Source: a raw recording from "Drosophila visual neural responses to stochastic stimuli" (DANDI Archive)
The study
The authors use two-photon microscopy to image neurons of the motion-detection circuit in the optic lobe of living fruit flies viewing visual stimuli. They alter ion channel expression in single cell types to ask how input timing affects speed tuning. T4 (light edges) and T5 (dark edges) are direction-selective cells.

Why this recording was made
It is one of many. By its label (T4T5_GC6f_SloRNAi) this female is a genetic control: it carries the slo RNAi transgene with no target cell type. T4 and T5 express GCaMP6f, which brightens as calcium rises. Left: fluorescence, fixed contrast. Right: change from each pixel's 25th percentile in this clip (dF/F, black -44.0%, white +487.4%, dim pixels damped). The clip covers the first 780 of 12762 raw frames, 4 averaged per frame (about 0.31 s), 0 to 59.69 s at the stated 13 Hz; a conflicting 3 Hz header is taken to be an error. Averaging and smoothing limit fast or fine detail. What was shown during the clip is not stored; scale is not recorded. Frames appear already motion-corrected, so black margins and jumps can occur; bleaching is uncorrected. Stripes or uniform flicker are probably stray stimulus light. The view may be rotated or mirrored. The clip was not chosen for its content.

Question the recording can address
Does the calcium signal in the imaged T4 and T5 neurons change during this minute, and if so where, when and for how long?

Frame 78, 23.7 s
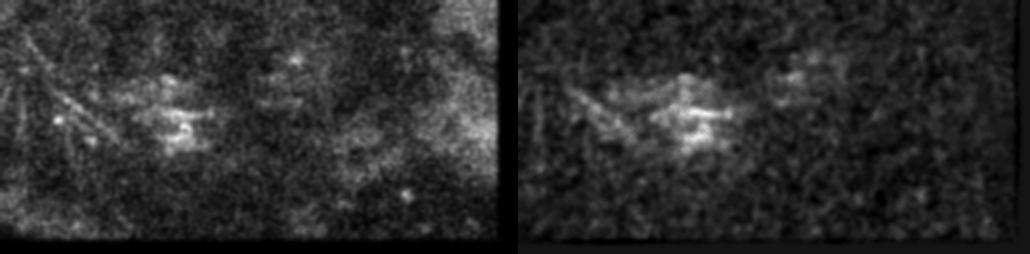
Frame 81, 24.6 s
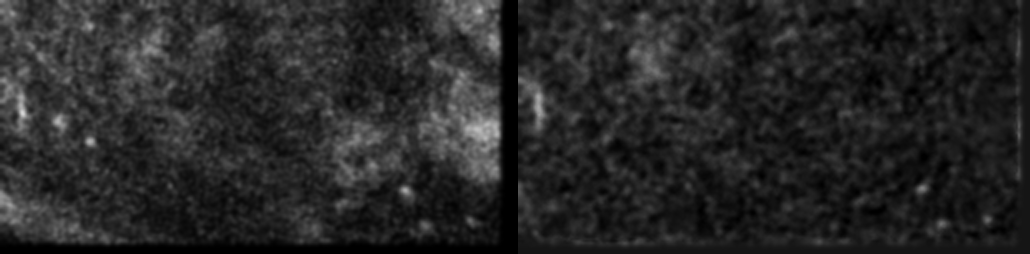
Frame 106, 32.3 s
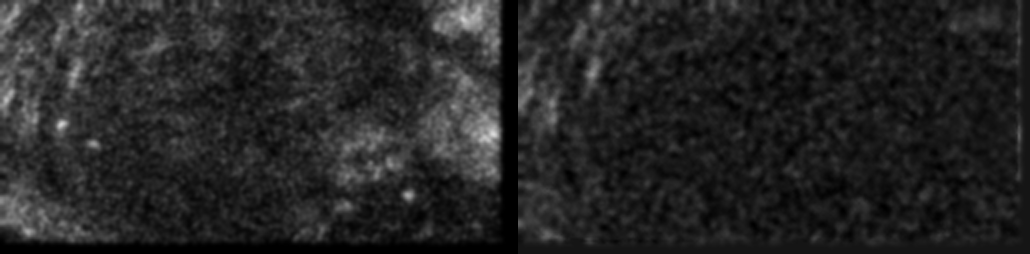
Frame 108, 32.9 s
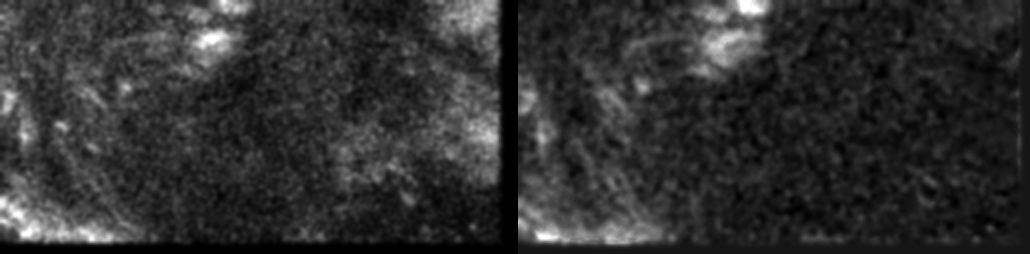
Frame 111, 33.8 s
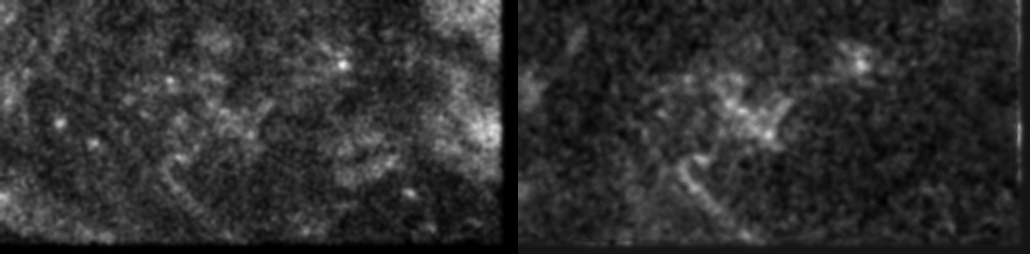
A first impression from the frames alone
A satellite group keeps an almost constant offset from the main travelling cluster. Seen: at 23.7, 33.8 and 45.8 s a small second group is active with the main group, displaced the same way by roughly a fifth to a quarter of the imaged width (by eye on the contact sheets). The recruitment order is forward at 23.7 s and reversed at the other two. No clear satellite appears with the clusters at 11.7 or 59.7 s. Inference: this could be a second retinotopic sheet or layer in register with the first, a second band of visual space, or a different cell class. Its absence in waves 1 and 5, the two forward waves on rising light, suggests selectivity rather than simple spread. The notes call it merely a separate group.

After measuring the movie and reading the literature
A second activity patch follows the first
As a patch of activity sweeps through a fly's motion-detecting cells, a fainter second patch keeps pace beside it, probably because one moving image drives two stacked copies of the same map of visual space.

T4 and T5 cells report local motion to the lobula plate, whose four stacked layers each prefer one direction. The first reader saw a small second group of active terminals beside the main moving one and suggested a second sheet in register.

Two tests that would identify the sheets cannot be run: stimulus direction and layer anatomy are not stored. One part of the claim also fails. The satellite is not absent from both forward, rising-light waves. Wave 1 has it weakly. Wave 5 starts with the same lower pair, but the clip ends before the upper satellite would peak.

What is seen is solid. The satellite exceeds every quiet frame in all four complete waves (z 8.7-20.6 against at most 3.5). Its height follows that of the main group within each of five waves (rank correlation 0.83-1.00), and shuffling frames inside waves more than doubles the scatter of the offset, at three detection thresholds. Neighbouring frames are not independent and the territories were drawn on the same data, so the p values are optimistic. The separation is about a quarter of the image in mid-field and narrows lower down. Averaging four frames smears the groups but should not put a patch 60 pixels to the side.

In this fly, both groups step sideways when the wave reverses, in seven of eight readings each, as opponent layers would give. At equal height the satellite leads in one direction and trails in the other, in eight of eight readings, so its timing reflects a tilted map and not a fixed delay.

Those two features did not carry over. In rec_15982183 a second group keeps register in four of five waves, but it does not step consistently, and its lag shows no reversal. In rec_15983193 the bands run in a different order. Three other movies were not clearly testable. Register is thus counted in two flies; four alternating bands in one.

My best explanation, at about 80%, is that one edge drives terminals in different lobula plate layers at matching positions in visual space. That the edge is oblique, or local tuning diagonal, is a guess at about 50%. A second object is the main rival.

This is ordinary biology. The nearest paper I opened, PMC5047565, reports two response regions for diagonal motion, and PMC8769539 reports diagonal, gradually shifting tuning within layers. The source paper was not readable. The one possible extra, a relatively stronger satellite for dark edges, holds in two flies and fails in a third. Presenting edges in four known directions while imaging several depths would settle layer identity.

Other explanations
(a) Separate band of visual space or second object: about 10%. For: stimulus unknown; satellite does not step consistently in rec_15982183. Against: continuous register, and the step here. (b) Lobula (T5 dendrites) or another cell class: about 6%. For: satellite relatively stronger in waves 2 and 4 here. Against: present in presumed ON waves 1 and 3; the far-right patch that may be lobula rises only in wave 4. (c) Artefact of motion, averaging or display: about 2%. Against: shifts within 3 px; signal in the raw panel. Four-frame averaging (0.31 s) smears groups along their path and adds to offset scatter, but the main group's path does not pass through the satellite's mid-field position, so it would not create a patch 60 px sideways. Excerpting did produce the apparent absence in wave 5. No depth projection is stated. (d) All-or-none selectivity against waves 1 and 5: about 5%; wave 1 contradicts it and wave 5 is cut off. A graded difference remains.

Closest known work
Nearest opened: PMC5047565 (Yue 2016). Diagonally moving gratings activate T4/T5 terminals in regions overlapping those of the two component cardinal directions. Same: one stimulus, two response regions. Differs: response maps to gratings in the parts read, not a moving pair followed frame by frame.
PMC8769539 (Henning 2022; opened): GCaMP6f in T4/T5 terminals, ON and OFF edges, diagonal tuning shifting gradually over retinotopic space. Differs: ROI tuning maps; no travelling pair in passages read.
PMC5582866 (Haag 2017; opened): states the four-layer direction code and four T4 and four T5 per column, which predicts register.
PMC12488493 (Zhao 2025; search abstract only): dendrites set T4/T5 preferred directions and are mapped over the field of view.
Left as new: only the frame-by-frame illustration, in two flies, of an arrangement these papers predict.

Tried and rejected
Fixed satellite site: rejected. Fixed conduction or synaptic lag: rejected here because the lag changes sign with direction in 8 of 8 readings; in rec_15982183 the lag is mostly near zero and shows no sign change. All-or-none absence in waves 1 and 5: rejected for 1, untestable for 5. Motion artefact: rejected. Same order of direction preference across bands in every fly: came out negative. Satellite stepping with direction in rec_15982183: negative. ON/OFF bias: two of three flies. Not runnable: known-direction edges, neighbouring depths, layer markers.

